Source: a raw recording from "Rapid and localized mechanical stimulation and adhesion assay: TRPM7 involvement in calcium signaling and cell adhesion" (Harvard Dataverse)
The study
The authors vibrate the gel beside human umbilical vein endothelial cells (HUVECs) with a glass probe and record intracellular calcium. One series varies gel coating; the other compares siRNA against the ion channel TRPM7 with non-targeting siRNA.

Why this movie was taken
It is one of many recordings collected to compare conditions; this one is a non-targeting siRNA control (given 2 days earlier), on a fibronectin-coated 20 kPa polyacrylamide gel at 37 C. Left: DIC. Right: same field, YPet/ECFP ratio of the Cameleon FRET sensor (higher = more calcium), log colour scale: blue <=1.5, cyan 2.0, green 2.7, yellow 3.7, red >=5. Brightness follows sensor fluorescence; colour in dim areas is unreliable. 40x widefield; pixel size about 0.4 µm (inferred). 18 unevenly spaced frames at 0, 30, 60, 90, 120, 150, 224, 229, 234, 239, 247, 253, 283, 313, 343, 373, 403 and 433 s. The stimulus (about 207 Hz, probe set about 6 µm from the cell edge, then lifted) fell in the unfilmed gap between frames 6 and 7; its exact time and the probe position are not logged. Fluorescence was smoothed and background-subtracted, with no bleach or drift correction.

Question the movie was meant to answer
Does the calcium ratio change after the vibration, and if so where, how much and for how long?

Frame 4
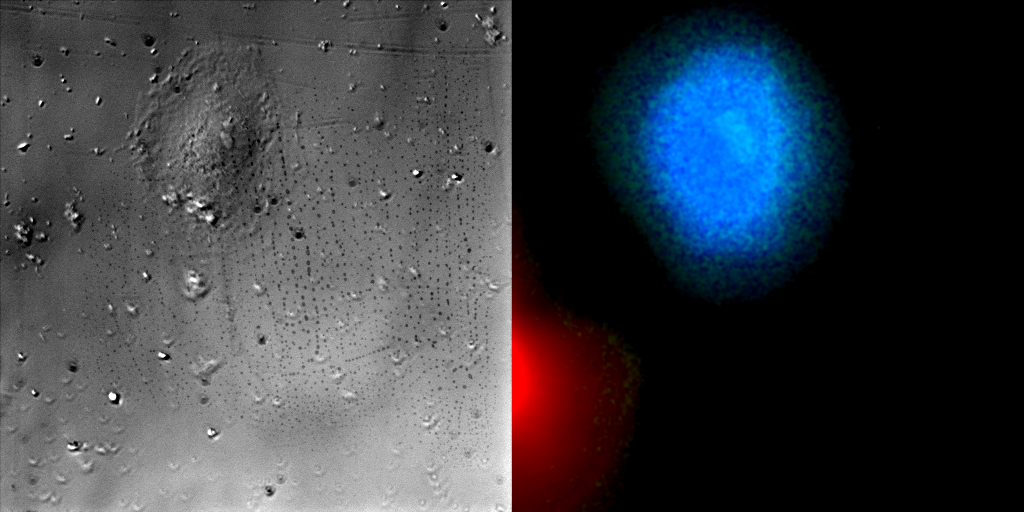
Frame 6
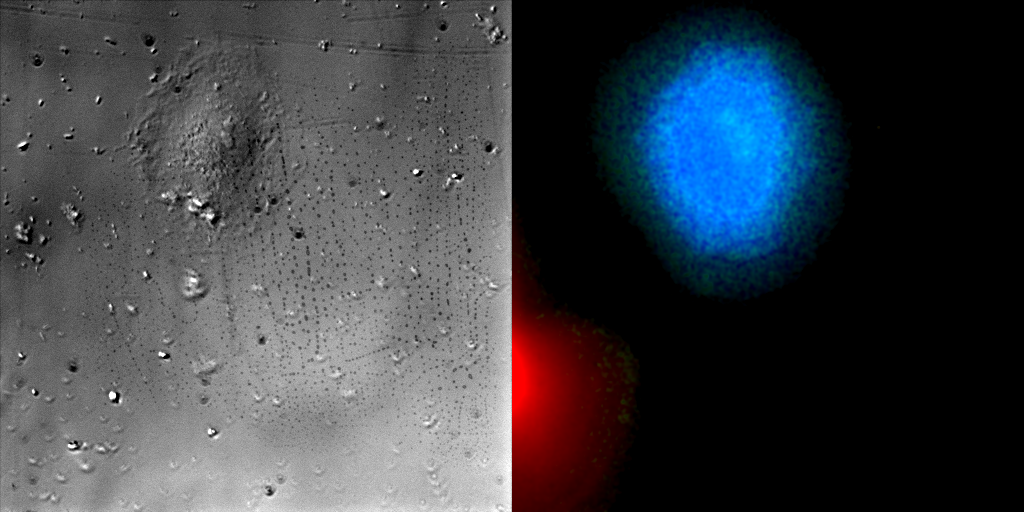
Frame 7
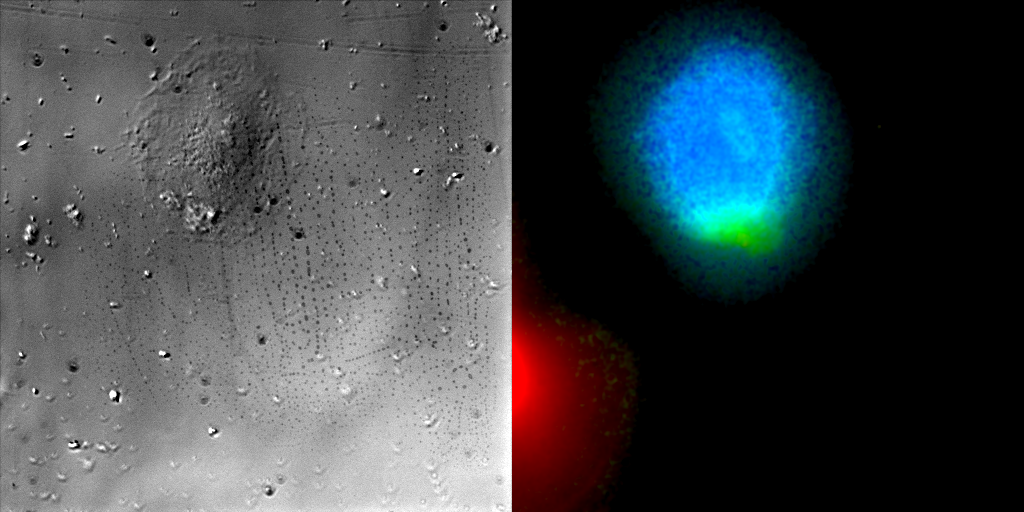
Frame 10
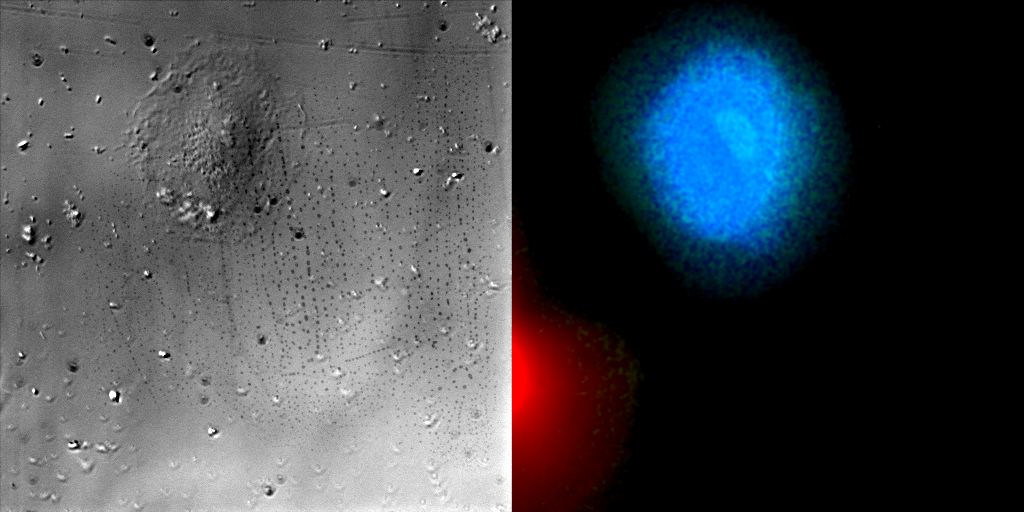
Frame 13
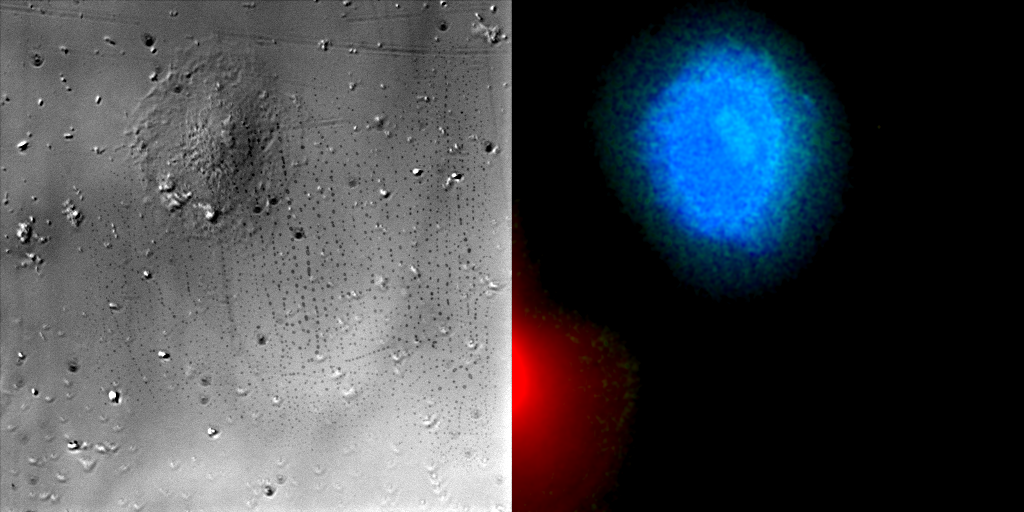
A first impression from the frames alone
Steep one-edge calcium gradient that collapses within about 15 s and does not become a regenerative wave. Seen: in the first post-stimulus sample (224 s listed) the Cameleon ratio is about 2.7 at one edge, about 2 some 16 µm inward and near baseline elsewhere. The edge falls to about 2.0 at 229 s, 1.8 at 234 s and baseline by 239 s. The body and probable nucleus peak later and by only 0.04-0.06. Known: buffered cytosolic calcium diffuses at roughly tens of µm²/s, so a 16 µm gradient should flatten within seconds to about ten seconds without a source. Inference: entry or release was probably still running, or had stopped only seconds before 224 s. The unlogged stimulus therefore either ended just before filming resumed or the local source outlasted it. Weak distal spread argues against self-propagating ER release. Brief membrane wounding, or the tail of an earlier whole-cell response, could look similar.

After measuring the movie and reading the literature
Brief calcium flash at one edge fades locally
After a brief vibration of the gel beside it, one side of this blood-vessel cell shows a strong calcium rise that fades within about 15 seconds and hardly reaches the rest of the cell, which is the ordinary local response that the authors had already described.

Some needed tests cannot be run here: opposite changes in the raw YPet and ECFP channels, calcium-free medium, store depletion and a membrane-impermeant dye. A source-timing test was run and is inconclusive.

The observation stands. In the first frame after vibration, the lower margin of this cell has a ratio of 2.65 against 1.748 (scatter 0.004), about 2.0 at 16 µm inward and near baseline on the far side. The margin falls to 2.01, 1.81 and 1.75 at 229, 234 and 239 s; body and probable nucleus peak at 229 s by about 0.05. The same search in six pre-stimulus frames finds at most 0.09, against 1.03 here. Widefield blur of about 9.5 µm is as wide as the gradient, so its true steepness is unknown, but blur cannot make the transient one-sided rise.

The interpretation is partly supported. The weak distal spread is measured: +1.4% in the far third against +20% in the near third, whereas the second stimulus of C14 reaches +115% and +163%. This argues against a self-propagating wave in this cell. The claim that entry was running until seconds before 224 s is plausible, but fits do not settle it: all exceed noise about threefold, and preference for an added source changes with the assumed calibration. The protocol answers the stimulus part better: filming resumed immediately after vibration and probe lift, and vibration was gone within seconds.

Counts limit generality. A lower-edge rise exceeds its pre-stimulus maximum in four of five other movies, one of them weakly; three of five are clearly local. Collapse within 15 s occurs in one of five, a dim noisy spot, while C11 keeps its gradient over 40 s. TRPM7 siRNA cells C8 and C12 show local rises too, so these movies do not implicate TRPM7.

The cause is inferred. Stretch-activated entry is favoured by the group's earlier inhibitor work. A brief wound remains a serious rival: the outline moved inward, edge brightness fell by 17-19%, and laser-wound studies report similar depth and closure times.

The phenomenon is ordinary here. The source paper says most cells show a transient rise near the probe with weaker response farther away, and its Fig 3 caption describes it. The 2011 paper already separated local from global responses and showed that emptying stores makes them mostly local. Only a one-cell profile is added.

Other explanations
1. Short membrane wound (about 20%). For: outline moved, edge brightness fell 17-19%, granules at the edge were rearranged; laser wounds in PMC7895973 give local Ca2+, closure in 5-7 s, model penetration about 15 µm. Against: full ratio recovery by 239 s, but fast resealing would also give this, so it does not exclude a wound. No dye test.
2. Local store release only (about 10%). Against: PMC3203865 reports mostly local responses after thapsigargin and abolition of most responses by EGTA. That is another rig, so inference here.
3. Tail of a whole-cell response ending last at this edge (about 7%). For: the gap is 74 s and unfilmed. Against: body and nucleus still rise from 224 to 229 s; protocol resumes at once.
4. Source still active at 224 s: a sub-question, not an alternative cause; undecided.
5. Artefact of movement, smoothing, blur, colour scale or debris autofluorescence (about 3%). The 1.5 px smoothing (0.6 µm) and a constant blur of about 9.5 µm can widen the gradient but cannot make a rise of 1.03 that vanishes in 15 s while outline and granules stay changed.

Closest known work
PMC4422584 (opened; nearest): same cells, stimulus and local transient; no gradient profile or source-timing analysis found.
PMC3203865 (opened by passages; same group, 2011): HUVEC, vibrated gel, same sensor; 80% global, 20% local responses. Thapsigargin, U73122, Gd3+ and ML-7 gave mostly local responses; EGTA abolished most. Differs in horizontal vibration, 13 µm distance, no siRNA.
PMC7895973 (opened by passages): laser wounds in MCF7 modelled as influx, diffusion and removal; closure about 5.5-6.8 s. Real wound, other cell and sensor.
PMC4337650 (opened by passages): laser tweezers on human MSCs, ER release without external Ca2+; other stimulus and question.
Left as new: only a spatial profile of one cell, not a new phenomenon.

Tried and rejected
Drift, dim-pixel noise and a selection effect of searching for the largest rise. Decay without diffusion: fit error 0.208 against 0.110 with D = 50, noise 0.039. A source-timing verdict from model fits was withdrawn, because it changes sign with the ratio calibration and no fit reaches noise. C8's fitted source has an unbounded duration and is not trusted. An earlier wording that edge fluorescence is not lost was wrong and is withdrawn. Brightness saturation prevented recovering YPet and ECFP separately. Searches mainly returned the group's own papers.

